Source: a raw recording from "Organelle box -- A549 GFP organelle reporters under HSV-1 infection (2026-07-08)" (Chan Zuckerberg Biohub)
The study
Live A549 human lung adenocarcinoma cells, each well carrying one GFP-tagged organelle marker, are left uninfected or given mCherry-tagged herpes simplex virus 1 (HSV-1) at MOI 3. With this marker there are 32 infected fields (wells B4, C4) and 18 uninfected fields (A4, D4); fields of one well may overlap and are not independent replicates.

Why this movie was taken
It is one infected field of a systematic collection following organelles, cell form and nuclei with and without virus; it was not chosen for what it shows. Top left: GFP-PEX3 (peroxisomes), maximum projection that may not span the full cell depth. Top right: label-free phase reconstructed from brightfield, one plane. Bottom left: virus mCherry, which reports infection by filling infected cells, one plane. Bottom right: Hoechst (DNA), one plane. Seven frames at 0, 3, 6, 9, 12, 15 and 18 h after virus was added; cells can move, divide or detach unseen between frames. Spinning-disk confocal, 0.351 µm per pixel. Fluorescence is reduced in size, at fixed contrast with gamma 0.7; the brightest parts can saturate. Bleaching, drift and focus are uncorrected.

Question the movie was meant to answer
Do the peroxisome signal, cell shape, nuclei and viral mCherry change over 18 h after virus is added, and if so, when and in which cells?

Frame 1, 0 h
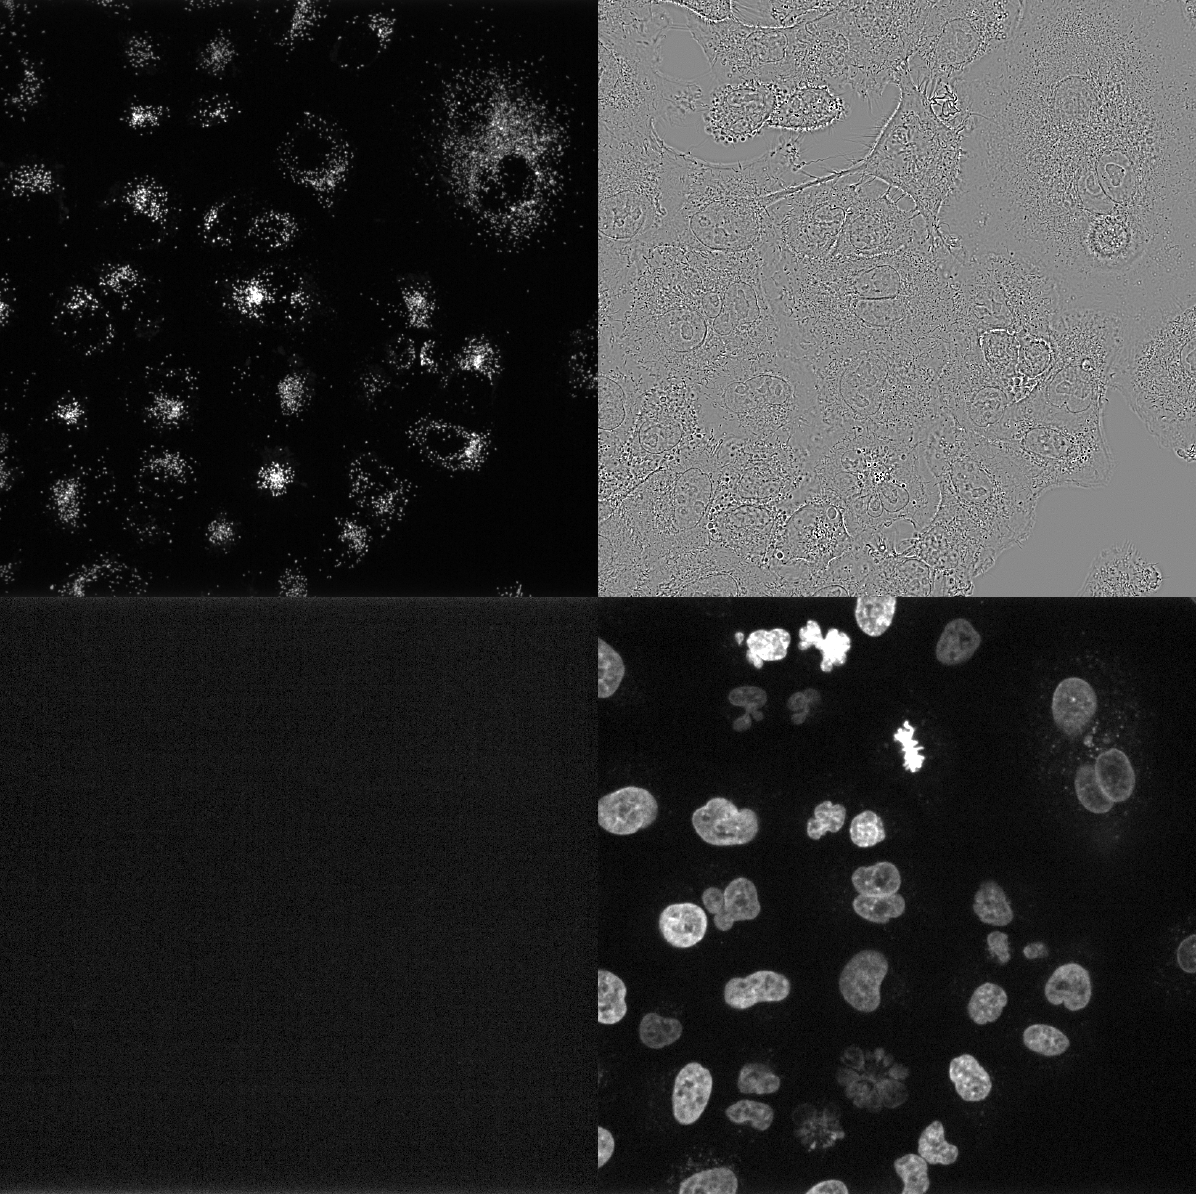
These A549 lung carcinoma cells form a loose epithelial sheet with open edges, and GFP-PEX3 marks their peroxisomes, which oxidise very-long-chain fatty acids and handle hydrogen peroxide. PEX3 sits in the peroxisomal membrane, where it helps bring in other membrane proteins. Peroxisomes also carry MAVS and contribute to antiviral signalling in other work, so a virus might be expected to alter them. HSV-1 delivers its DNA to the nucleus, where it is transcribed and replicated, and mCherry should accumulate only once viral genes are expressed.

At 0 h no cell shows mCherry above background, as expected before expression; this does not tell us which cells have taken up virus. Most cells are spread flat, with discrete peroxisomes gathered beside or around the nucleus. One very large cell, apparently with several nuclei, scatters many peroxisomes through its broad cytoplasm.

The starting population is already uneven. One cell holds a compact chromosome plate, consistent with metaphase, so some cells are cycling. Others have lobed or fragmented nuclei, including two petal-like rosettes, and a rounded pair sits in a gap in the sheet. These abnormalities precede viral expression and probably reflect faulty divisions or stress, so later odd nuclei cannot automatically be blamed on HSV-1.

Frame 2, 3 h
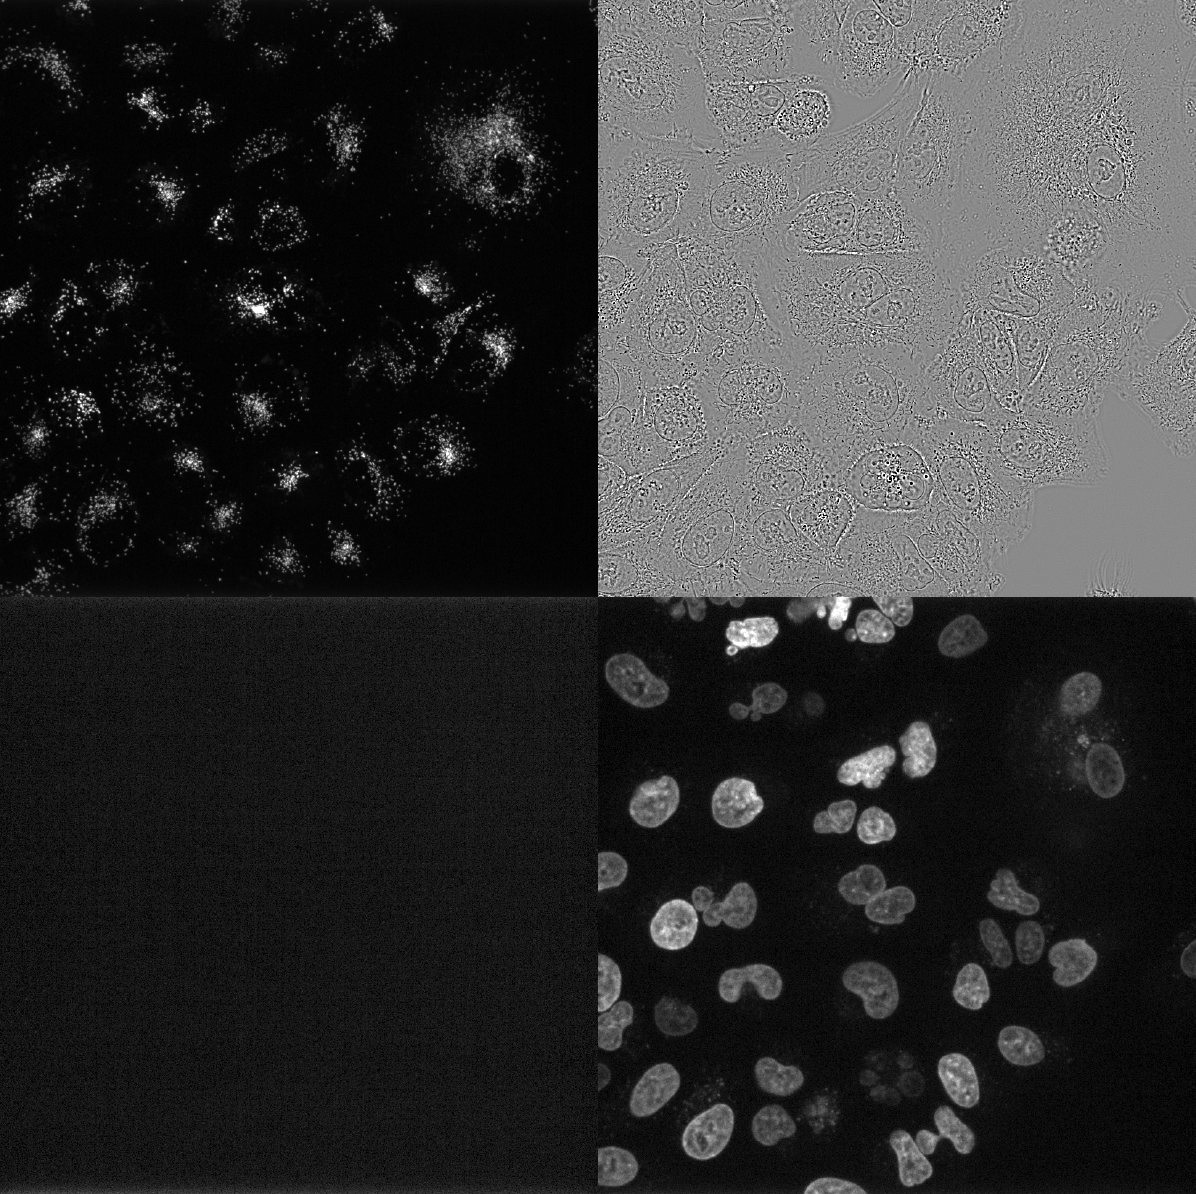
The sheet is still behaving like a growing epithelium, with no detectable viral expression: mCherry stays at background in every cell. HSV-1 may already have entered nuclei and begun early transcription, but this reporter cannot show that until enough fluorescent protein has been made and matured.

The metaphase cell has evidently completed division. Its plate has been replaced by two bright, irregular nuclei in neighbouring spread cells, each with its own peroxisome group, so both daughters inherited peroxisomes. Two small compact nuclei deeper in the sheet have enlarged as their cells flattened, probably daughters leaving mitosis. In the upper gap, one of the rounded pair has spread while its partner stays round; recent division now explains that pair better than stress.

The cell with the larger rosette has instead contracted and become vacuolated, and its nuclear lobes look dimmer and more separate, perhaps partly from focus. Because it was already abnormal at 0 h, this is probably pre-existing damage. Elsewhere peroxisomes remain discrete and perinuclear, without a shared shift.

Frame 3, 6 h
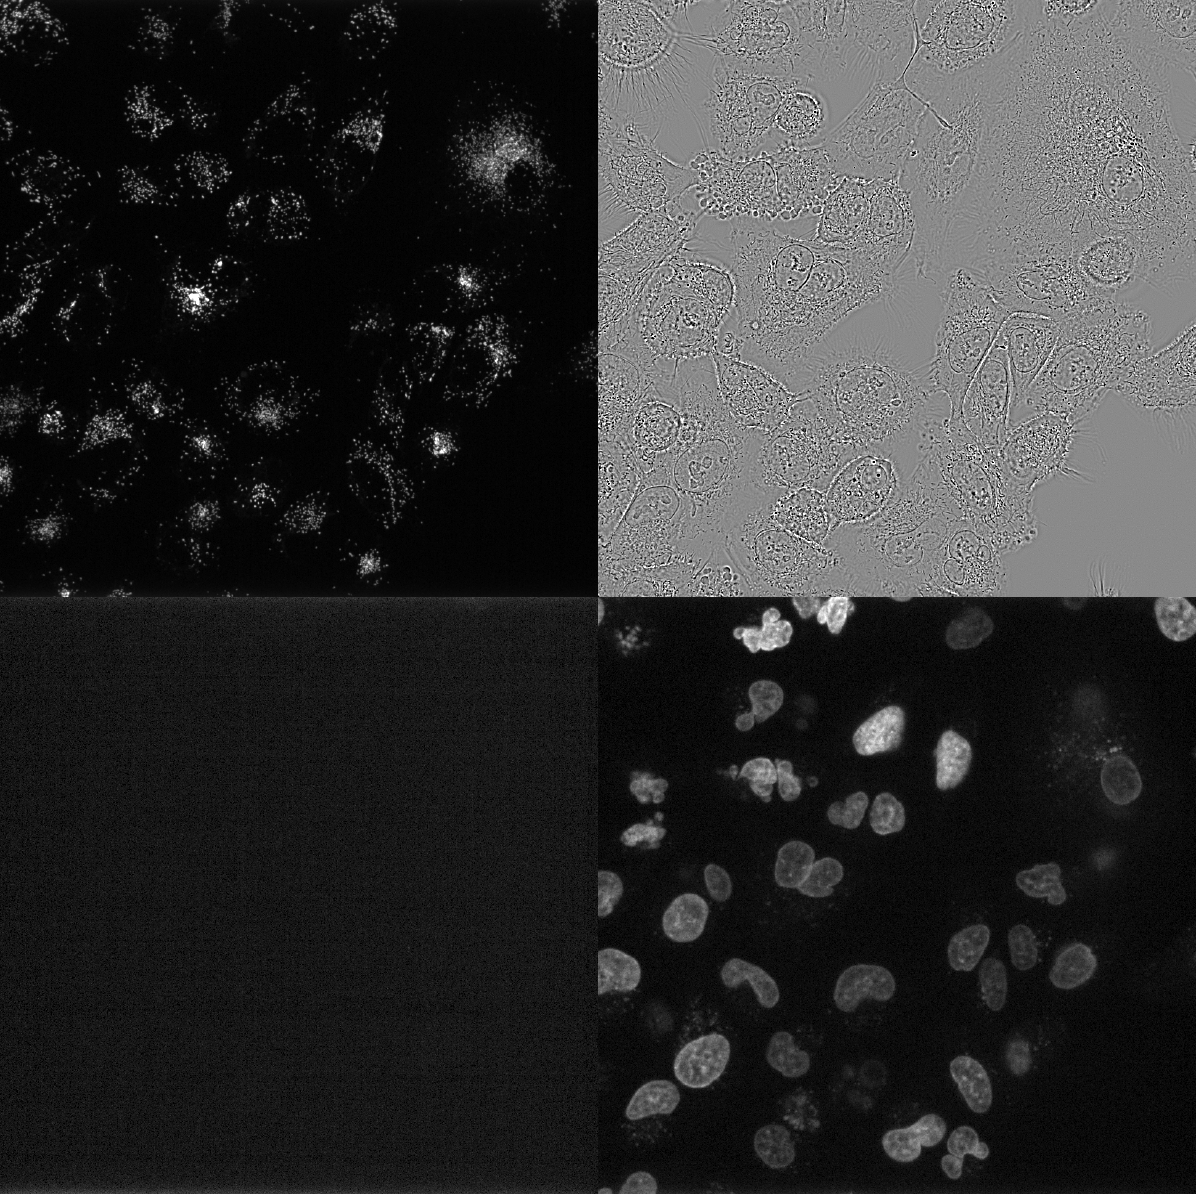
Two more cells have apparently divided, so the virus has not yet stopped cycling across the sheet. Each had a large, bright nucleus on the left side at 3 h; in each place there are now two smaller, lobed nuclei with fragments nearby. One pair lies in adjoining cells with blebbing edges and separate peroxisome groups. The stray fragments suggest chromosome missegregation, a fault already likely in this population at 0 h. The earlier daughters' irregular nuclei have become smooth ovals, as expected when nuclei re-expand in G1.

Cells are also pulling apart: gaps have widened, and several edges have left retraction fibres. Early infection could weaken adhesion, but migration or mitotic contraction could do the same. Viral expression is at the edge of detection: two cells cut by the top border stand above background, and a contracted cell of about 430 µm² near the lower-right margin may carry a trace.

Peroxisomes remain discrete, but the field's PEX3 signal is about a fifth below 0 h, a fall not seen in uninfected fields. It precedes most visible mCherry, so an early effect such as host shutoff is possible. The round cell in the upper gap still has not spread, which weakens my recent-division explanation for that pair.

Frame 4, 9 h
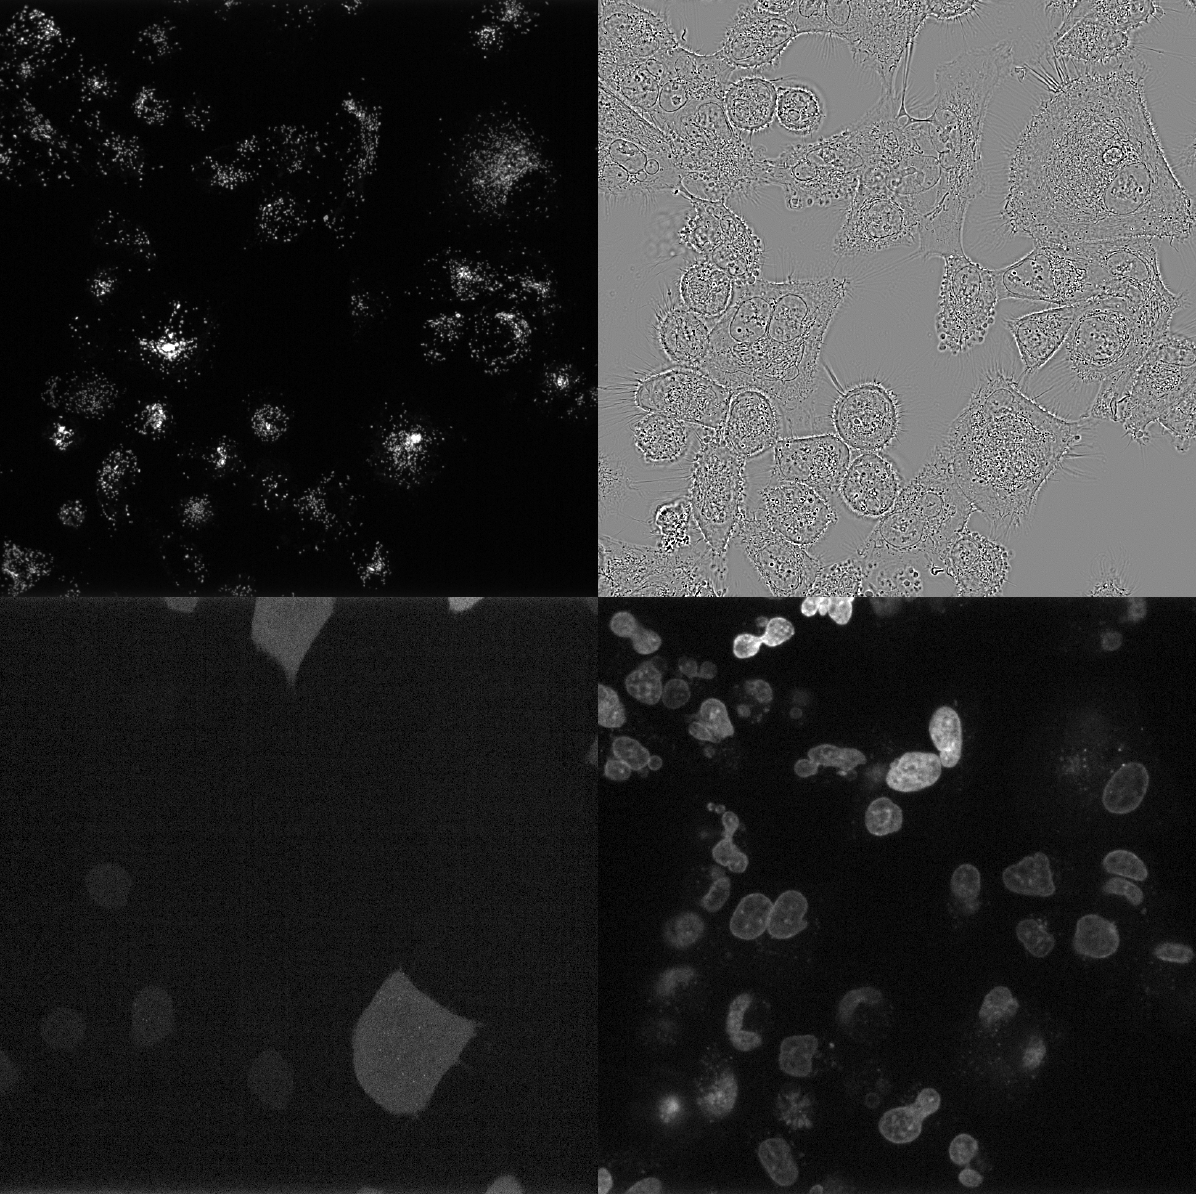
Viral gene expression is now clear, but only in some cells. mCherry fills two well-spread cells, one at the top edge and one in the lower right, where traces lay at 6 h, and faintly fills several rounder cells. At MOI 3 such unevenness could reflect how many genomes entered each cell, when they entered and how each cell responded.

The lower-right leader has probably fused with neighbours. The contracted cell of about 430 µm² at 6 h has given way to one of about 1,400 µm², with at least two nuclei around a central mass of organelles, while two adjacent cells can no longer be found. Detachment or overlap of those neighbours is the alternative.

Many cells are rounding and the sheet is opening. The cell with a kidney-shaped nucleus and the larger round cell of the upper pair have rounded with mCherry barely above background, while the brightest cells stay flat. Rounding is a known HSV-1 effect, but it does not track reporter level. The giant cell has drawn in its edges, leaving retraction fibres, without visible mCherry.

The leader has a dense peroxisome cluster, but so does an mCherry-negative binucleate cell, so clustering cannot be attributed to infection. PEX3 signal is now nearly 30% below 0 h, and the broadly spread giant cell has lost more than half of its own, so rounding out of the imaged depth is not the whole cause. Nuclei show no clear infection-specific change.

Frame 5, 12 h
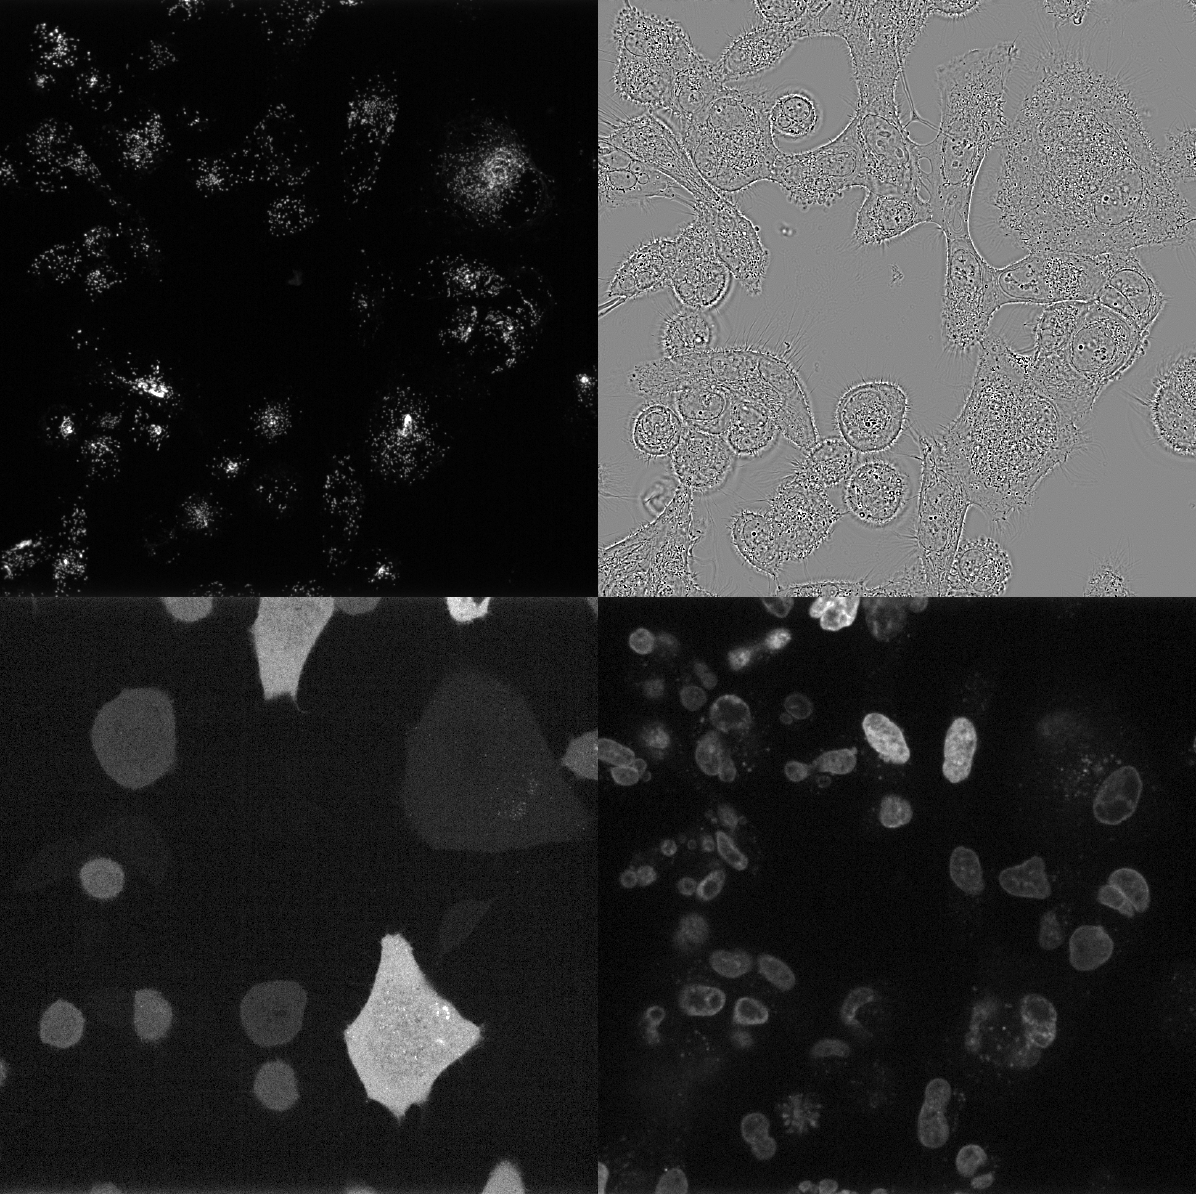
Viral expression is now spreading through the population as well as rising within cells. The two flat cells that led at 9 h contain much more mCherry, the round cells that were faint have brightened, and the giant cell has become faintly positive. The round cell with the kidney-shaped nucleus has gone from a trace to clearly positive, so it was infected as it rounded, though this does not prove that infection caused the rounding.

Shape still does not follow reporter level. The giant cell has re-spread slightly, from about 2,800 to 3,200 µm², despite expressing mCherry. The larger round cell of the upper pair, which carried a trace at 9 h, has probably flattened, since a positive flat cell now lies in its place.

The lower-right leader now shows at least three nuclear bodies arranged around its organelles, strengthening the case that it is a small syncytium. Bright mCherry foci overlap one nuclear body; if the tag is on a structural protein, these could be assembly sites or aggregates.

Some nuclei now have a bright DNA rim and dim interior, including those of the flat upper cell and a round positive cell. Expanding HSV-1 replication compartments push host chromatin outward in other work [PMC6832731], so this may be an early nuclear effect; a similar nucleus lies in a cell with little mCherry.

Peroxisomes remain discrete while PEX3 signal keeps falling. The leader's cluster has loosened, but the binucleate cell, still close to mCherry background, stays clustered.

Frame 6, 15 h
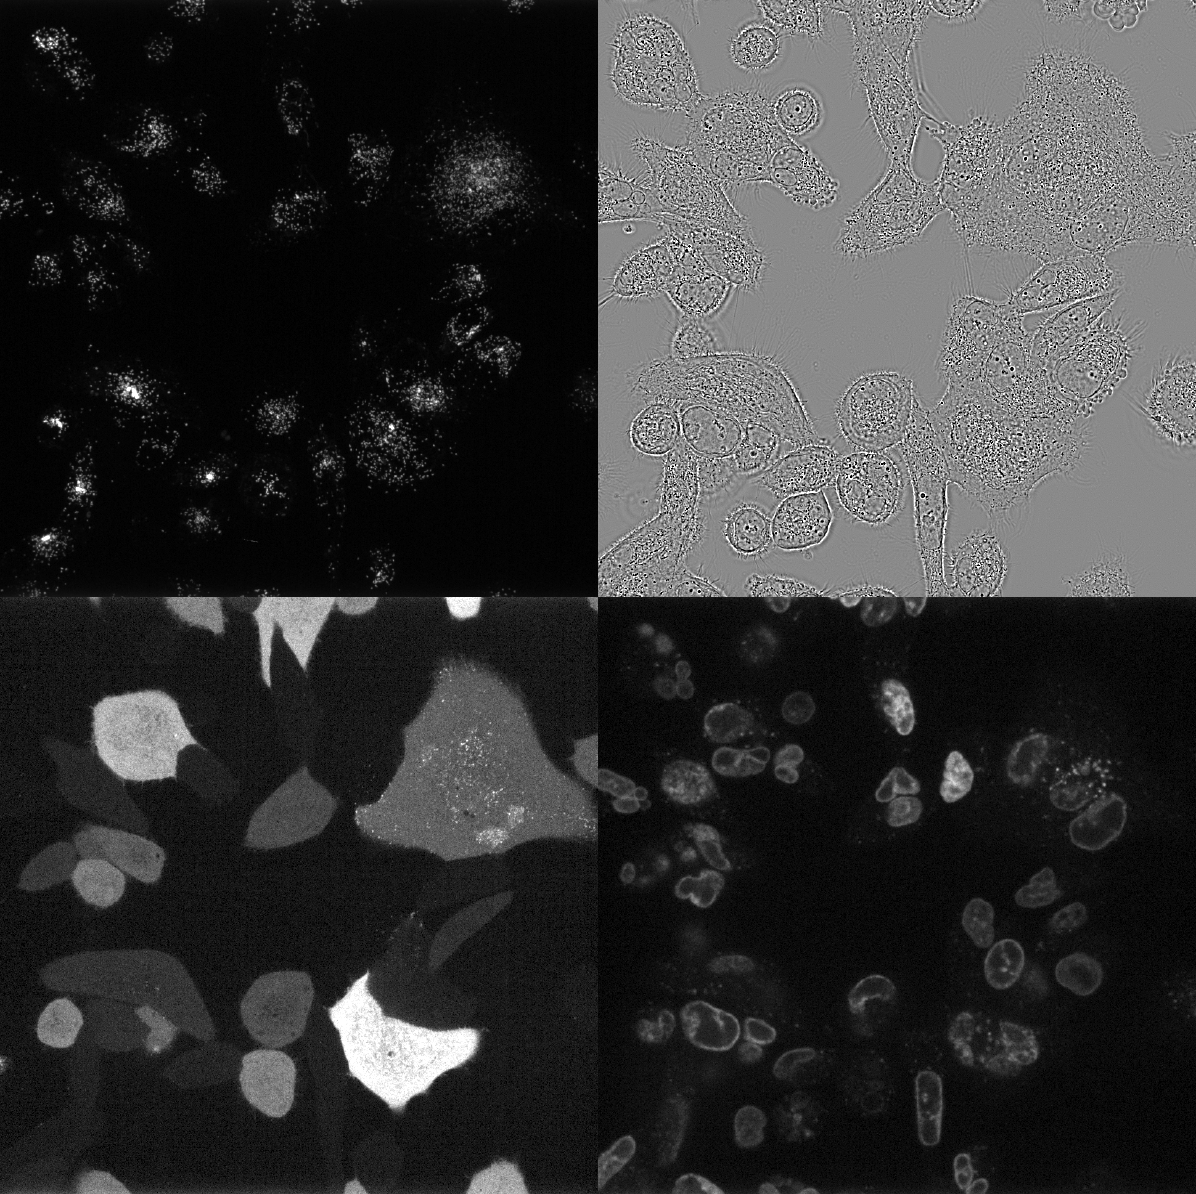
Infection is now visible across much of the sheet. Many cells that looked negative at 12 h carry weak mCherry, while the giant cell and the flat upper-left cell have brightened strongly and the lower-right leader is largely saturated. The newcomers could be slow first-round infections or cells infected by new progeny. One clue favours spread in places: a neighbour of the leader with almost no diffuse mCherry already carries bright puncta at its far edge, as if it had received particles before making much reporter. Sharp mCherry steps show that most touching cells remain separate, the multinucleate leader being the likely exception.

In the giant cell, mCherry puncta have multiplied: granular patches overlap a nucleus, where a few specks lay at 12 h, and others now reach the cell edge. If the tag is on a virion protein, this could reflect particle assembly and export; aggregates or endosomes are alternatives.

More nuclei show DNA rims and dim interiors, including in weakly positive cells. Such nuclei are rare in uninfected fields, which strengthens the case for chromatin displacement over a focus effect.

PEX3 signal has fallen by over 40% since 0 h, while uninfected fields hold theirs, so dimming is the shared peroxisome change. Arrangement is not shared: the giant cell keeps a broad cloud no wider than before, and the dome-shaped binucleate cell, now weakly positive, keeps the dense cluster that preceded its mCherry. Many positive cells remain flat.

